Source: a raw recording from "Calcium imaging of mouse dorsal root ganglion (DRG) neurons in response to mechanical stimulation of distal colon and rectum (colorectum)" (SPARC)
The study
The authors image mouse dorsal root ganglia (DRG) ex vivo, still connected to the colorectum, to characterise how colorectal sensory neurons respond to mechanical and chemical stimuli and where they lie.

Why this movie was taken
It is one of many recordings made across ganglia, mice and stimuli, not selected for what it shows, and may be uneventful. It shows the L5 DRG of a male mouse (17.2 weeks, saline group). VGLUT2 sensory neurons express GCaMP6f (brighter when calcium rises); widefield. The file name indicates mucosal shear (fluid flow along the colorectal lining); onset times are not recorded. Only a small share of a ganglion's neurons serve the colon. Top: fluorescence as deposited, reduced in size. Bottom: same field, aligned, each spot's rise over baseline relative to its surroundings (black none, white 4%), lightly smoothed in space and time. It hides field-wide changes; focus shifts, movement or debris can light it up, and rings or crescents when tissue shifts are probably dust on the optics. 175 frames, one in 12 of 2100, 0 to about 35 s (timed from this mouse's other recordings); brief events can be missed. Scale not recorded.

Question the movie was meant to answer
Do any neurons in this ganglion change calcium during the recording, and if so, which and when?

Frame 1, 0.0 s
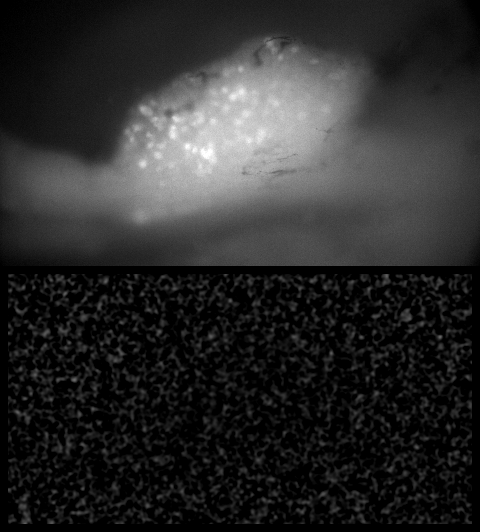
The L5 ganglion holds the cell bodies of sensory neurons, each with one axon that splits toward the periphery and the spinal cord. Here dozens of GCaMP6f-expressing somata stand out as round bright spots, densest toward one end of the ganglion, over a haze that is probably out-of-focus neurons and axons; paler tissue continuing from the ganglion is likely nerve or root. The dark branched streaks on the surface may be pigment cells or vessels.

When fluid shears the colorectal lining, mechanically sensitive endings should depolarise and fire. Spikes travelling up the axon can invade the soma and open voltage-gated calcium channels, so GCaMP6f would brighten quickly, then fade as calcium is pumped out or sequestered. In mice, colorectal afferents are known to come mainly from thoracolumbar and L6–S1 ganglia, so few L5 neurons, perhaps none, may respond; most serve other targets such as the hindlimb.

At this moment no neuron shows a calcium rise above baseline: the map carries only fine, noise-like texture that extends equally beyond the ganglion. Steady brightness differences between somata do not indicate firing, since they can reflect GCaMP6f expression, depth or resting calcium. The ganglion therefore appears quiet, although whether shear has begun is unknown.

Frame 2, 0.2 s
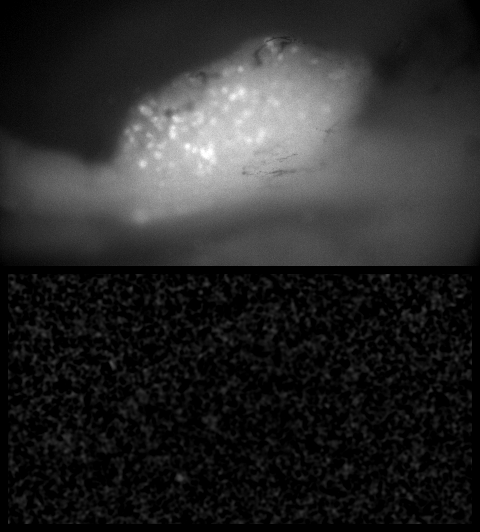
One site at the ganglion's lower margin may already be gaining calcium, while every distinct soma stays at baseline. Within 0.2 s a roundish, soma-sized spot appears there, away from the dense group of somata and where no distinct cell body is visible. Although faint, it is stronger than the flicker elsewhere, and the unprocessed fluorescence at that place is about 2% higher than in the first frame. A neuron lying out of focus could produce it. Drifting debris could too, so it counts as a response only if it grows and then decays over the following frames, as a somatic calcium transient should. A fainter short streak lies just outside the ganglion, where there are no somata, and is probably debris.

GCaMP6f usually brightens within tens to hundreds of milliseconds of spiking, so a burst at the very start of the recording could show this quickly. Whether shear has started is unknown, and the other visible neurons give no sign of it.

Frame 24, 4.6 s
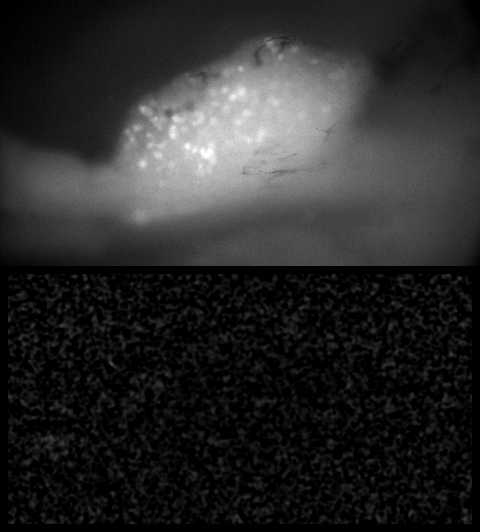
One candidate neuron at the ganglion's lower margin probably had a calcium transient lasting about 2 s. The spot noted at 0.2 s is near its full strength by 0.4 s, peaks at about 1.0 to 1.2 s, fades from 1.6 s and is lost in the flicker between 2.4 and 2.8 s, staying compact and in place. This meets the earlier test of growth then decay, so the 0.2 s spot was probably the start of a rise. The local fluorescence rises only about 4%. In mouse ganglia imaged this way, one spike gave more than 3% and the signal returned to baseline within 1 to 2 s (PMC6513768), so anything from one spike to a short burst could suffice. No distinct soma is visible there, so the cell may be deep or out of focus, and passing debris remains possible. A single event cannot separate shear-evoked from spontaneous firing.

The densely packed somata stay at baseline. The streak outside the ganglion waxes and wanes at one fixed place, so it is more likely dust or a fixed speck than neuronal activity.

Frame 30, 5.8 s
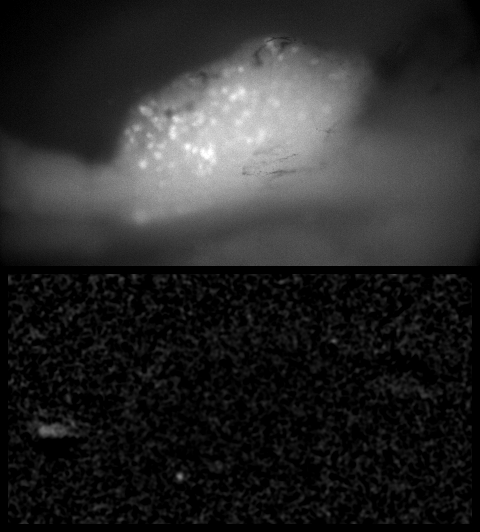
The candidate neuron at the ganglion's lower margin begins a second calcium rise just after the whole preparation starts to move. The nerve or root tissue first lights up near 4.8 s, with a dark zone above it, then shows a stronger band with the dark zone beneath at 5.8 s, when a fainter patch appears beyond the opposite end. A small displacement of the ganglion itself begins at about 4.4 to 4.6 s, so this is tissue shifting rather than axonal calcium. In this mouse's other L5 and L6 recordings the tissue also first shifts at 4.4 to 4.8 s, so the stimulus, here probably flow, may well start then.

The neuron's compact spot, at the same place as the earlier transient, leaves the flicker near 5.2 to 5.4 s and is brightest at 5.8 s. A repeated rise in one soma-sized place favours a firing neuron over passing debris, with spikes letting calcium in faster than pumps and buffers remove it. The timing fits a response to flow, but the earlier transient came before any movement, so ongoing spontaneous firing fits too. A faint point near a soma at the far end could be movement. The densely packed neurons remain at baseline.

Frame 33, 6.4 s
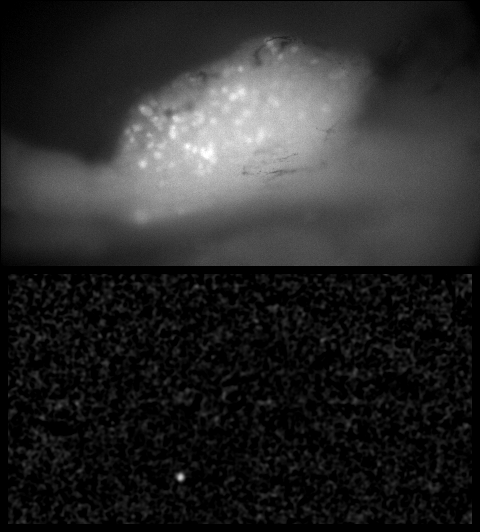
The candidate neuron at the ganglion's lower margin keeps gaining calcium: its GCaMP6f signal climbs at each step from 5.8 to 6.4 s while staying compact and in place. The rise has now lasted about 1 s since 5.4 s, with no decay yet. That suggests the neuron is still firing, with each spike adding calcium before pumps and buffers clear the last, rather than a single brief burst. The local rise has reached only about 5 to 6%, but haze from surrounding tissue would dilute the true change in a blurred or deep soma.

The band along the nerve or root tissue is strongest at 6.0 s, fades by 6.2 s and is gone by 6.4 s, as is the patch at the opposite end. The ganglion has not returned to where it lay before 4.4 s, though; it stays slightly displaced and keeps trembling, so only this one swing has ended. The neuron brightens steadily while the movement signal rises and then disappears, which makes motion a poor explanation for its rise. The other somata remain at baseline, so any response is confined to this one cell; whether shear drives it remains unknown.

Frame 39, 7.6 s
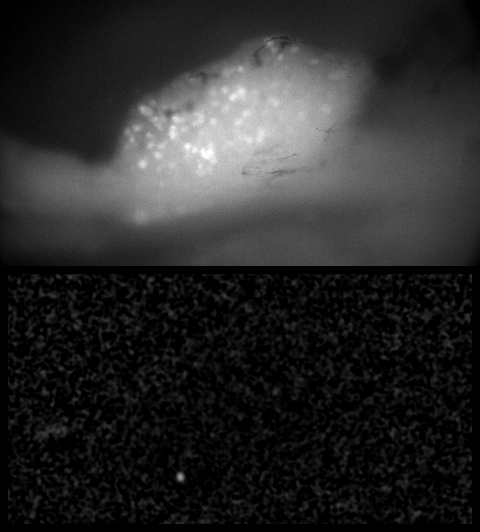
The candidate neuron at the ganglion's lower margin has passed its calcium peak and is starting to recover. Its GCaMP6f signal holds near maximum from 6.4 to about 6.8 s, then eases down from roughly 7.0 s to a clearly dimmer but still elevated level at 7.6 s, without spreading or moving. Spiking has probably slowed or stopped, so calcium pumps and buffers now outpace entry; the indicator's own unbinding of calcium also slows the fall. This second event is larger and longer than the one near 1.0 s, which suggests more spikes. The rise, plateau and gradual decline strengthen the case for a real somatic transient over debris, and a very faint rounded blur in the raw fluorescence there fits an out-of-focus cell body.

The nerve or root tissue shows only weak, diffuse patches at 6.6 and 7.6 s, probably residual movement. The densely packed neurons stay at baseline, so no group response to shear is evident.

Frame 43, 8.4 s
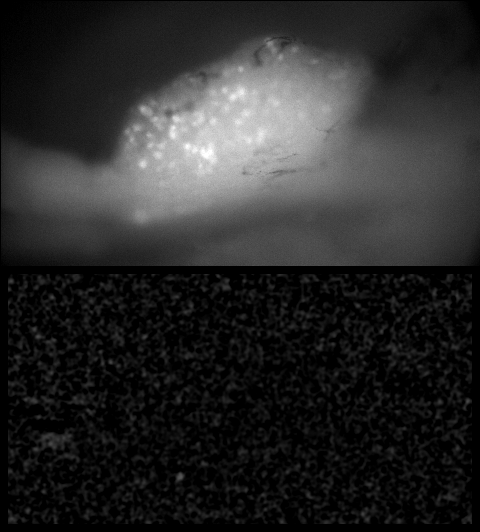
The candidate neuron at the ganglion's lower margin is recovering, but is not yet at rest. Its GCaMP6f signal falls steadily from 7.6 to 8.4 s, in the same compact place and with no new upward step, yet about 40% of the peak rise is still left at 8.4 s. The cell has therefore probably slowed or stopped firing while pumps and internal stores clear the remaining calcium. The event has so far lasted about 3 s. In mouse ganglia imaged this way, GCaMP6f usually returns to baseline within 1 to 2 s of a spike (PMC6513768). A fall still this incomplete about 1.5 s after the peak therefore suggests a larger calcium load, or a few late spikes topping it up.

The nerve or root tissue brightens along a band with a dark zone beneath it at 7.8 s; by 8.4 s the order is reversed, with the dark zone above. That reversal fits tissue rocking back and forth, not axonal calcium, and the neuron's decline does not follow it. The densely packed somata remain at baseline.

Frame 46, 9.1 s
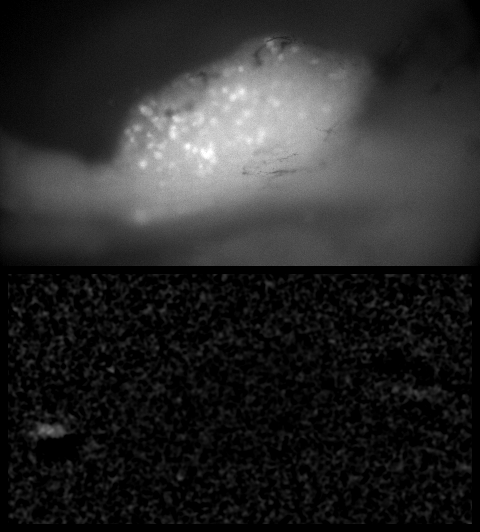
The candidate neuron at the ganglion's lower margin continues its recovery, but still holds a little extra calcium. Its GCaMP6f signal falls to about a quarter of the peak rise by 8.9 s and is no lower, perhaps slightly higher, at 9.1 s. One late spike could cause that pause. So could movement, because the tissue shifts at the same moment. Otherwise the fall is smooth, so firing has probably almost stopped while pumps and internal stores bring calcium back toward rest. The second event has now lasted more than 3.5 s.

The nerve or root tissue moves again: by 9.1 s it shows a bright band with a dark zone beneath, while a fainter patch appears beyond the ganglion's opposite end, much as at 5.8 s. Paired changes at both ends fit the whole preparation shifting, perhaps with flow or gut contraction, rather than axonal calcium. Any brightening of the neuron with this strong movement is slight compared with its peak, so movement alone is unlikely to explain the large rise near 6.8 s. The densely packed somata remain at baseline.

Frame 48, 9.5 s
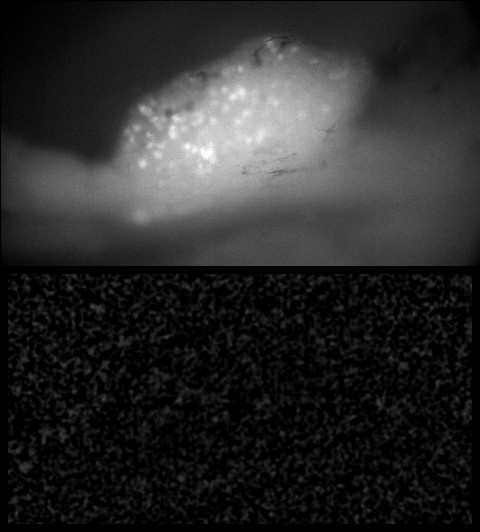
The candidate neuron at the ganglion's lower margin is close to rest. Its GCaMP6f signal still holds about a third of the peak rise at 9.3 s and falls to about a quarter at 9.5 s, where it is hard to tell by eye from the flicker but is still slightly raised. Influx has therefore probably stopped, with clearance nearly complete. The second event has lasted a little over 4 s, although its latest step down coincides with a movement and may not be purely calcium clearance.

The nerve or root tissue keeps its bright band and dark zone at 9.3 s, then loses both by 9.5 s, while the patch beyond the opposite end fades. Such an abrupt, shared change fits the preparation swinging back, not axons clearing calcium independently. No densely packed soma rises through this movement. The ganglion is therefore nearly quiet again, with no sign of a wider response to shear.

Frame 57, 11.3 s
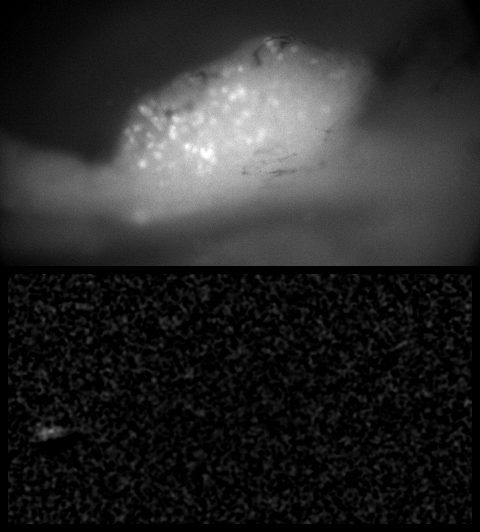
The candidate neuron at the ganglion's lower margin finishes its recovery. Its last trace of GCaMP6f signal drains away between 9.5 and about 10.5 s, and it starts no third rise up to 11.3 s. No densely packed soma brightens either. After two events, this return to rest suggests intermittent rather than sustained firing, though shear timing is still unknown.

The only other clear change is in the nerve or root tissue, where a short patch appears at 9.7 s and persists to 11.3 s with uneven strength. Axons passing through could carry calcium during spiking, but a rise would be expected to follow their length and fade smoothly. Instead the patch waxes and wanes, and its dark flank lies above it at 9.7 s, beneath by 10.1 s, above again at 10.9 s and beneath at 11.3 s. These reversals fit tissue rocking, perhaps past dust on the optics, and probably reflect repeated small tugs from flow or gut contraction rather than neuronal activity.

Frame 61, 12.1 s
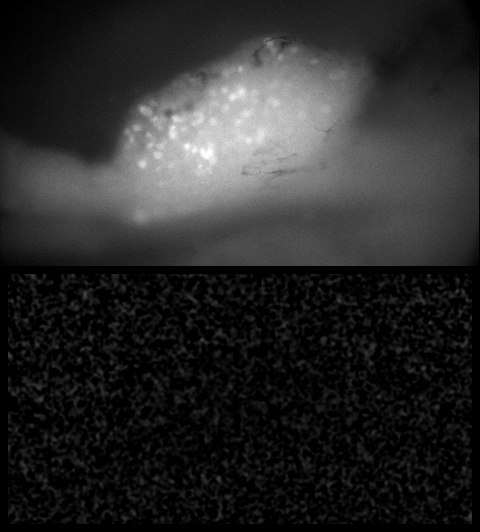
The ganglion's neurons are still at rest, and the movement signal on the nerve or root has faded. The patch there dims at each step from 11.3 s, is barely visible at 11.9 s and is gone by 12.1 s. The dark zone beneath it disappears over the same period. Axons clearing calcium could produce a smooth fade like this, but they would not explain the dark flank vanishing along with it. The preparation has not come to rest, however: the ganglion stays offset by roughly a twentieth of a soma's width from where it lay before 4.4 s and still trembles from frame to frame, so whatever is tugging it probably continues.

No neuron shows a convincing calcium rise. The candidate cell at the lower margin stays at baseline, about 2 s after its second event ended, and no densely packed soma rises clearly above the background flicker. This small displacement therefore did not visibly recruit neurons here, although a few spikes could raise somatic calcium too little to detect in widefield haze.

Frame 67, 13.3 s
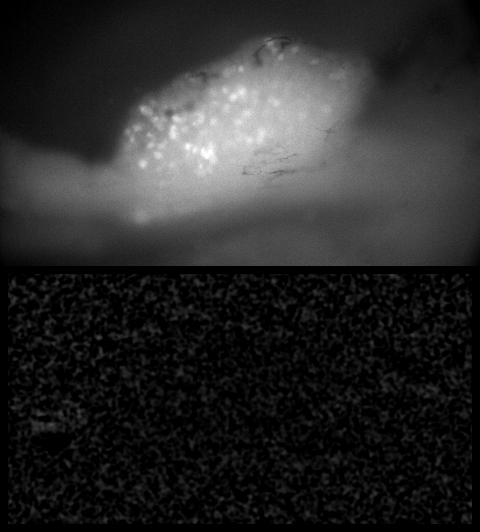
The ganglion's neurons remain at rest while the preparation keeps trembling and the attached nerve or root tissue lights up again. The nerve shows no patch from 12.1 to 12.9 s, although the ganglion still jitters slightly from frame to frame. By 13.1 s a faint patch returns on the nerve or root with a dark zone beneath it, and both are slightly stronger at 13.3 s. This is the same pairing as in earlier displacements, so a larger tug is more likely than axonal calcium, which would not by itself produce a dark flank.

The candidate neuron at the lower margin has stayed near baseline for about 3 s; at 13.3 s its site shows at most a trace, within the range of the flicker and coinciding with the movement. No densely packed soma rises above the flicker. If flow causes these tugs, it is not visibly recruiting neurons here, but gut contraction or handling could also cause them.

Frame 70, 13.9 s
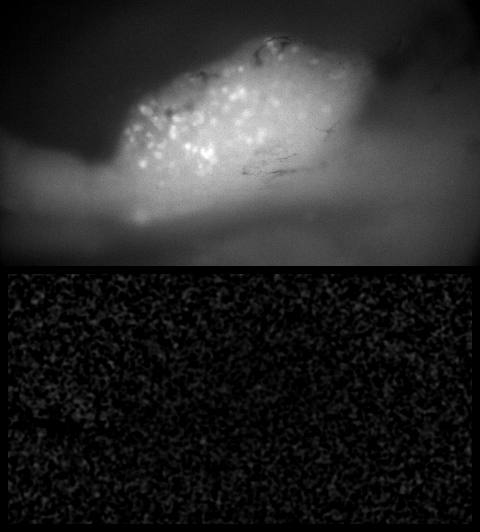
The ganglion's neurons remain at rest, and the patch on the nerve or root that began near 13.1 s has mostly faded. It weakens by 13.5 s and is lost in the background flicker by 13.7 s, with only a trace of its dark flank left. At 13.9 s a thin dark zone lies slightly higher, with a very faint patch along it, and the ganglion itself is still trembling, so the tissue is still moving. A signal that fades in under half a second and then reappears displaced fits tissue rocking better than axons clearing calcium.

No densely packed soma rises above baseline. The candidate neuron at the lower margin shows at most a trace near 13.5 s that does not exceed the flicker and coincides with the movement, so it does not count as an event. Its two earlier events therefore remain the only probable neuronal activity so far. Without a known shear onset, this quiet spell could mean that flow is absent or that these cells do not respond steadily to it.

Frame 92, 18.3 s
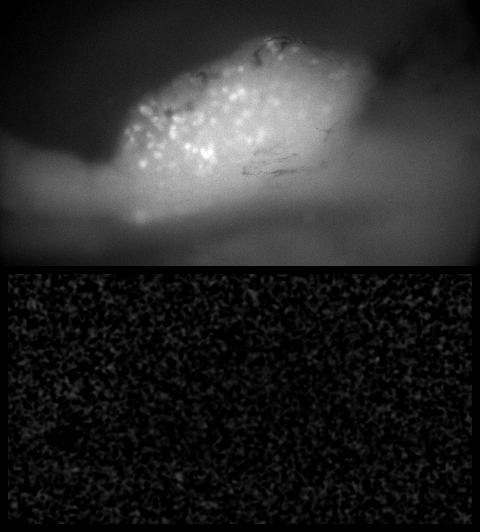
The candidate neuron at the ganglion's lower margin probably fires again, ending about 7 s near rest. Its site shows only background flicker up to 16.7 s and the first hint of a rise at 16.9 s. By 17.1 s a compact spot stands out, at the place of the earlier events; it peaks near 17.3 s, stays almost as strong to 17.9 s, and is down to about half by 18.3 s. A rise within about 0.4 s that holds for most of a second fits a short burst of spikes, with calcium now being cleared. This looks more like the event near 1.0 s than the larger one at about 6.8 s.

The preparation's trembling dies down near 16 to 16.5 s, just before this event, and the nerve or root tissue shows no movement band at 17.5 s, so displacement is unlikely to explain the rise; a faint dark zone returns there only at 18.3 s. Three irregularly spaced events favour intermittent firing, spontaneous or driven by varying flow. The densely packed neurons stay at baseline.

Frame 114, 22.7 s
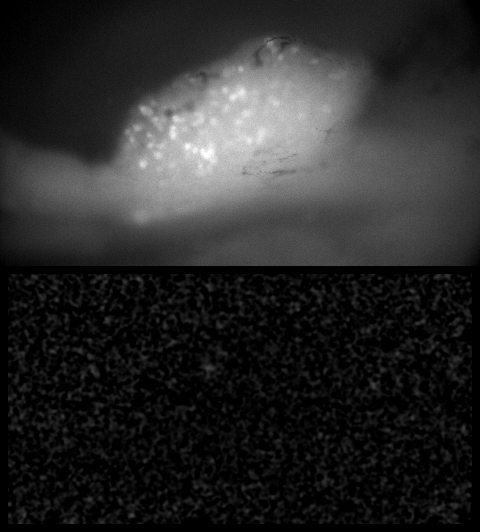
The candidate neuron at the ganglion's lower margin fires again, and a second neuron may be joining. The first cell is nearly back at baseline at 19.1 s, bright by 19.7 s, and then holds close to that level until about 22.1 s before being lost in the flicker at 22.7 s. Calcium held up for about 2.5 s suggests repeated spikes or short bursts that kept topping it up before clearance won. Only about 1 s separates this event from the previous one, so the two may belong to one irregular bout of firing.

Within the main group of somata, a faint, diffuse rise appears by 21.1 to 21.3 s, is clearer at 21.9 s and persists at 22.7 s in the same place. Its blurred edge fits a deeper soma whose light scatters through the tissue. No movement band accompanies it, so slow calcium entry into a second neuron is plausible, but the local fluorescence rises by less than 1%, so a local focus change remains possible. The two signals overlap for only about 1 s, so they do not show a shared drive from shear. The other somata stay at baseline.

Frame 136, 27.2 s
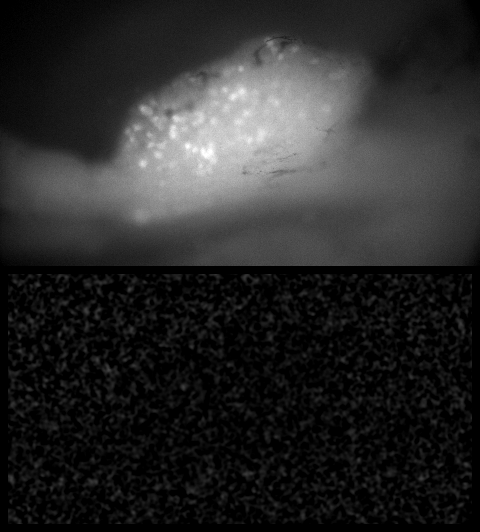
The second candidate neuron, within the main group of somata, loses its small calcium rise over about 2 s and the ganglion returns to rest. Its diffuse GCaMP6f signal weakens by 23.3 s, recovers slightly at 23.7 to 23.9 s, then fades into the flicker between 24.3 and 25.3 s. Beginning by 21.3 s, it therefore lasted roughly 3 to 4 s in one place. That gradual rise and uneven fall fits a few spikes whose calcium was then cleared, in a deep or blurred soma. It happened once and stayed close to the noise, so a slow local focus change is still possible.

The neuron at the lower margin starts no new event. A very faint point beside other somata strengthens slowly and continuously from about 24 s to 27.2 s, with no sharp onset, so slow drift is as likely as calcium. The crescent just outside the ganglion at 25.7 s is probably dust. Near 26.6 s the ganglion makes one tiny abrupt shift; in this mouse's L6 shear recording and its other L5 shear recording the tissue also shifts at about that time, so flow may be ending. No group of neurons responds together, so shear, if present, produces no visible population response.

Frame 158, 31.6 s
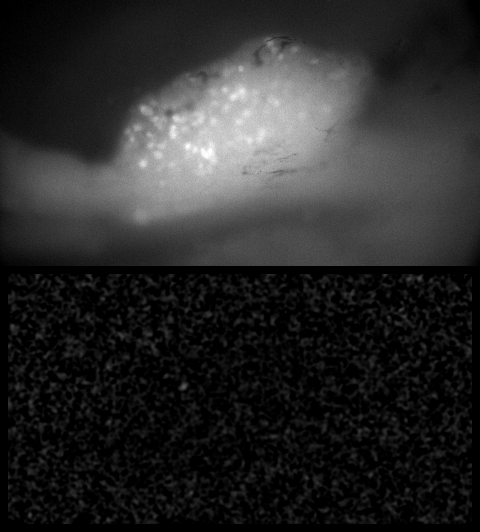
The candidate neuron at the ganglion's lower margin probably fires a fifth time, after about 6 s at rest. Its GCaMP6f signal leaves the flicker at 28.6 s, pauses to about 29.0 s, climbs again to a compact peak at 29.4 to 29.6 s, is about half as strong at 30.2 s and is lost near 30.8 s. The two-step climb suggests at least two groups of spikes, followed by calcium clearance, and the event lasts about 2 s, like the one near 1.0 s. No movement band accompanies it. If flow ended near 26.6 s, when the ganglion last shifted, this event came about 2 s later, which favours firing that does not need flow. The irregular gaps suggest intermittent firing, with shear neither shown nor excluded as the cause.

The faint point beside somata in the main group grows slowly but almost steadily in the same place, and is clearest at 30.8 to 31.6 s. A slow calcium rise in a neuron could explain it, but a gradual climb without a sharp onset or any decay fits slow drift of focus or position at a soma's edge at least as well. The other somata stay at baseline.

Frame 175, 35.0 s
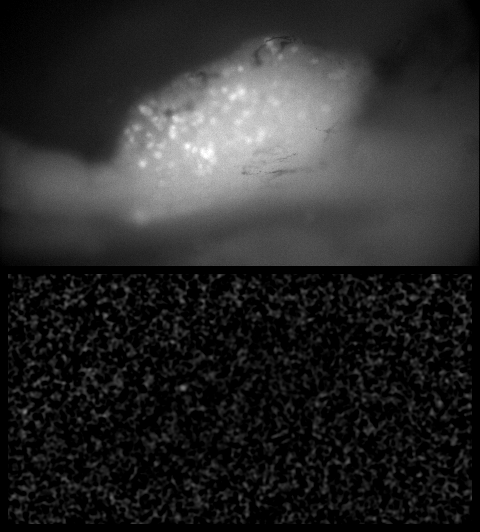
A point within the main group of somata keeps brightening slowly to near the end of the recording, but it is more likely drift than a firing neuron. It climbs almost steadily from about 24 s and is strongest from 32.2 to 34.8 s, staying compact and in place; at 35.0 s it is slightly weaker, when the background flicker is also stronger. A ramp of about 10 s has none of the fast onsets and 1 to 2 s decays expected of spikes. In another shear recording of this ganglion, at a different focus, the same place fades just as slowly over the first 20 s. Slow drift of focus or position at a soma's edge would explain both, although very sparse firing or a slow change in resting calcium cannot be excluded.

The neuron at the lower margin starts no further event, and the other somata stay at baseline. In this movie, then, one neuron probably fires intermittently, at about 0.2–2.4, 5.2–9.5, 17.1–18.5, 19.5–22.5 and 28.6–30.6 s, with one weak diffuse candidate near 21–25 s. Without a recorded shear onset, none can be called shear-evoked.

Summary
Sensory neurons in the L5 ganglion carry signals from the periphery to the spinal cord. Spikes that invade a soma open calcium channels, brightening GCaMP6f until pumps and internal stores clear the calcium. Here most visible somata showed no rise above baseline for 35 s. One probable neuron at the ganglion's lower margin fired intermittently: from 0.2 to 2.4 s, most strongly from about 5.2 to 9.5 s (maximum about 6.4–7.0 s, roughly 6% over local baseline), from 17.1 to 18.5 s, from 19.5 to 22.5 s, and from 28.6 to 30.6 s. Its soma is blurred, probably deep. One weaker candidate in the main group rose diffusely by less than 1% from about 21 to 25 s. A second point there brightened slowly from about 24 s to near the end and is more likely drift. The preparation trembled from about 4.4 to 16.5 s. Paired, reversing bright and dark bands on the nerve or root tissue indicate movement, not axonal calcium.

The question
Partly answered. One neuron at the lower margin very probably changed calcium, because a compact signal rose and fell in one place five times; a cell at the same place also rose and fell in a distension recording of this ganglion. The frame at 6.4 s shows it best: the map signal is strong and the raw fluorescence has a faint blur there that is absent at 0.0 s. At 11.3 s its site is quiet although the nerve or root tissue is moving, and at 18.3 s its third event has fallen to about half. The diffuse candidate is uncertain, and the slow point is probably not activity. Shear times are not recorded, but all three shear recordings examined from this mouse shift abruptly at 4.4–4.8 s and again near 26.5 s, which probably marks flow starting and stopping. If so, the neuron fired before, during and after flow. The movie could miss brief or field-wide changes, and the brightest cluster of somata is partly saturated, so a rise there could be hidden.

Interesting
1. The lower-margin neuron's first event came before the probable start of flow and its last about 2 s after the probable end, so at least part of its firing is probably spontaneous. In earlier work on this type of preparation, only 7 of 791 colorectal afferents lay in L5, and none of those responded to shear (PMC6513768), so this cell may not serve the colon. I am fairly confident of the firing pattern, but not of its cause. Recording before, during and after timed shear, then blocking the nerve with lidocaine, which silenced peripherally driven spontaneous activity in mouse L4 (PMC11017743), would test where the spikes arise.

2. Its largest event began within about a second after the first tissue movement, at the probable start of flow, yet later movements brought no comparable rise. Flow might have driven a response that then adapted, but coincidence is as likely, given the firing at other times. Repeated shear steps with gut motion filmed would separate these: a response should recur at each onset.

3. One point in the main group brightened over about 10 s, while the same place faded over about 20 s in another shear recording of this ganglion. Drift of focus or position is the likeliest cause; very sparse firing or a slow change in resting calcium is less likely. Confocal imaging with a calcium-insensitive reference marker would decide.

